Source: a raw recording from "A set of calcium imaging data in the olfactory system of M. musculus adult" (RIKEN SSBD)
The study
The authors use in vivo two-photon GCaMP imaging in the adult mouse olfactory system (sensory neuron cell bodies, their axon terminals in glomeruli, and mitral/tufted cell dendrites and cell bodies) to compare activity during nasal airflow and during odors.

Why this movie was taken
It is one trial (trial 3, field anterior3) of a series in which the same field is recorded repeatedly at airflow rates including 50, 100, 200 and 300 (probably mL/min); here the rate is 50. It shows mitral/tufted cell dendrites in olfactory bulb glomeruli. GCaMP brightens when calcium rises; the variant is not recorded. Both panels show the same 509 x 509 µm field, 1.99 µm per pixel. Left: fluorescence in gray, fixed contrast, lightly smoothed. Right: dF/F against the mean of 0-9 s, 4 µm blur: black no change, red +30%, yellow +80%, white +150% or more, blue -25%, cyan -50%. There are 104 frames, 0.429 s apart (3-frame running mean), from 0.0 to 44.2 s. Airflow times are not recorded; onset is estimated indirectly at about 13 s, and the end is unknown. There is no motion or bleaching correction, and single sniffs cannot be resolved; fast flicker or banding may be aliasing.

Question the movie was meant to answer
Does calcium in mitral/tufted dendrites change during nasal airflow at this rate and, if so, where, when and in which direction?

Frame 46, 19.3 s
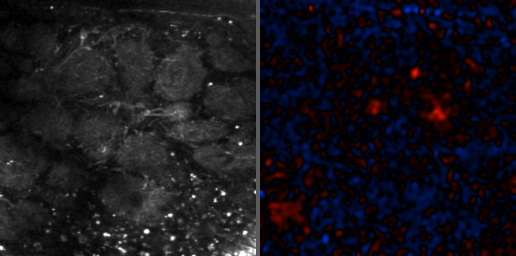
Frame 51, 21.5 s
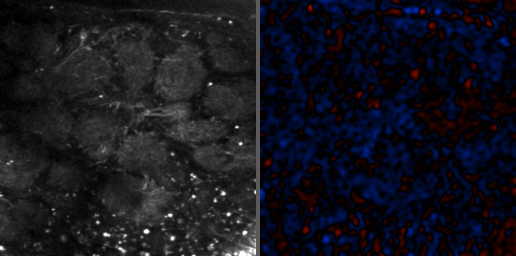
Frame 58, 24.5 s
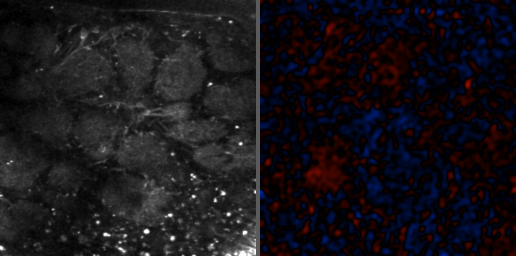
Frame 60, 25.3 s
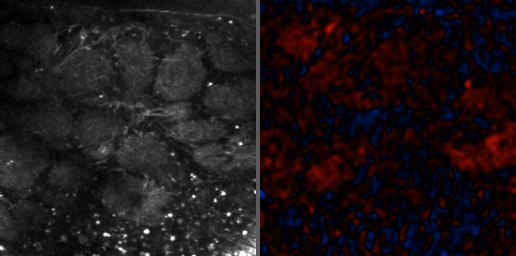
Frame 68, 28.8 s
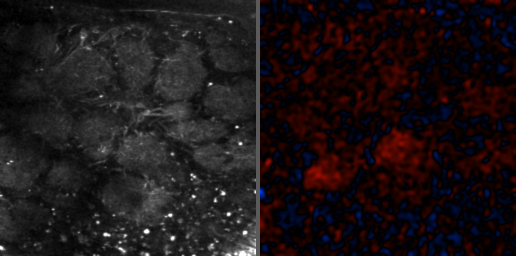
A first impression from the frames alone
A second set of glomeruli brightens about 10 s after the surge, in a staggered order, probably at airflow offset. Calcium rises about 10% from roughly 23 to 29 s: first in the tuft at the puncta, then the edge pair, then the tuft below the bundle. The strongest onset responders stay near baseline. Several participants were weak onset responders (puncta border, below the bundle, between the large round glomeruli), but the edge pair had responded well, so this is not a strict inversion. The notes report the same timing and glomeruli in three repeat trials, unlike the resting bursts. If airflow ends near 23-24 s, the bulb may signal the stop of flow with a partly different glomerular set. Release from inhibition, returning breathing-driven input or an offset response of pressure-sensitive receptor neurons could each produce it.

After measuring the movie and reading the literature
Smell-brain units brighten again after airflow apparently stops
In one mouse's smell brain, a weak ten-second airflow through the nose was followed, in 4 of 4 recordings, by a second modest brightening one to three seconds after the flow apparently ended, widespread but strongest in the same few relay units each time; after the strongest flow only one unit clearly rose above its resting level.

What cannot be tested comes first: flow duration never varies, there is no no-flow trial and no valve or breathing trace, so neither locking to the end of flow nor its cause is shown. All movies are one field.

The late brightening itself is real. Five regions brighten by 7-19% over rest at 24.9-29 s in this trial, and 19 of 20 region-trial steps at rate 50 exceed their null maximum. Post-flow maps repeat across four of four trials (r 0.68-0.74; 0.56-0.60 after removing shared drift), whereas rest maps do not.

It is not, however, a separate second set. In unselected tiles, 102-138 of 168 step up by more than 5% in each weak-flow trial, 55 pass stricter tests in all four, and the map is unrelated to the onset map (rho -0.02). The named regions are peaks of a wide, graded rise, part of it recovery from a dip and part possibly out-of-focus light. One strong onset responder, the bundle glomerulus, stays flat, but the oval beside it gains 3-8%. The stagger holds for one member only: the tuft below the bundle follows the puncta tuft by 0.9-2.3 s in four of four trials; the others are simultaneous within resolution.

Other rates supply a tentative clock. At 300, eight of eight sustained regions half-fall at 23.6-24.0 s; at 100 one does, though others decay earlier. Flow probably ended near 23 s and the rises follow within one to three seconds.

Rate matters, on one trial each. At 100, nine of 16 regions exceed their null rise; at 300, four of 16, of which only the puncta tuft is clearly above rest (about 24% in its core while its surround falls to 2-4%). By the fixed-window step that tuft does not exceed noise at 300 because it was still elevated beforehand.

Mechanism is open. Dips before overshoots suit release from inhibition, but the tuft that rises most is not suppressed first, and suppression does not predict the later level. Receptor offset or returning breathing-driven input fit about as well. Frame averaging blurs timing by about a second but cannot create a rise eight seconds after the surge.

The nearest opened paper is PMC13066794: post-odor OFF ensembles in mouse mitral/tufted glomeruli, inverted relative to ON. What is left as new is plain airflow and weakening with rate. The probable source paper (Iwata et al. 2017) and Wu et al. 2017 could not be read, so priority is unverified.

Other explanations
1. Receptor offset or pressure release, or returning breathing-driven or basal input (mechanism, about 0.35). For: the puncta tuft rises at all three rates, and at 300 it rises (6 to 24%) while strips around it fall to 2-4%; the widespread rise at 50 also suits a general return of input. Against: nothing direct; no axon or breathing data.
2. Rebound timed from onset, not offset (about 0.15). Duration never varies, so not excluded. Against: quiet until about 23 s, matching the collapse at 300.
3. Shut-off transient (valve, pressure) or residual odor as the trigger of an offset response (about 0.1): not testable.
4. Resting bursts or arousal (below 0.05): rest maps do not repeat; null steps smaller.
5. Processing artefact (below 0.05): the 3-frame mean smears times by about 1 s but cannot create a rise 8 s after the surge; dF/F without offset subtraction and neuropil spread change size and spatial extent, so part of the wide rise may be out-of-focus light; one plane only, so no projection. Slow drift adds to map similarity but does not explain it.

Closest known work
PMC13066794 (passages opened): nearest. Mouse M/T dendrite glomerular two-photon imaging; after odor ends, OFF ensembles anticorrelated with ON, lasting seconds, possibly release from inhibition. Same: compartment, post-stimulus glomerular activity for seconds. Differs: odors, not plain airflow; inverted there, unrelated to onset here (tiles rho -0.02). Left as new: plain airflow, and weakening at higher flow (one trial each at 100 and 300).
PMC3578271 (passages opened): juxtaglomerular OFF responses to odor, shown end-locked by varying duration; other cells, and the control missing here.
PMC6397952 (passages opened): M/T cells selective for odor decrements; total flow constant.
PMC3027679 (passages opened): rat M/T units and LFP with and without deodorized flow; no offset ensemble in the passages read.
PMC12506969 (passages opened): inhibitory interneurons scale with airflow, then return to baseline; no offset rise in the passages read.
PMC13116878 (passages opened): flow responses in about 50% of glomeruli (citing others); basal activity partly airflow-driven; no offset set in the passages read.
PMC8691435 (opened; only references matched, abstract read): clean-air responses in bee antennal lobe.

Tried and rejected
- A separate second set: not supported; 102-138 of 168 tiles step up by more than 5% at rate 50.
- Inversion of the onset map: ROI rho -0.61 came from partly finding-chosen ROIs; unselected tiles give -0.02, p 0.77.
- Prior suppression predicts the later level: no (rho 0.19; -0.05).
- 'At 300 only the puncta tuft rises': too strong. Below bundle (6.6 vs null 4.8), between-round (6.6 vs 3.2) and right-edge glomerulus (10.8 vs 3.4) also exceed null, ending at most 4.6% above rest; the puncta control does so too (1.5 vs 1.1). By the fixed-window step even the puncta tuft is within null SD at 300 (5.1 vs 5.3), because it was still elevated before; rise from minimum is 18.6 vs 9.4, and 2 of 168 tiles pass, both in that tuft.
- A check's rest windows for this rise test touched the onset and inflated its null; redone in a check.
- Puncta tuft before edge pair: not resolved.

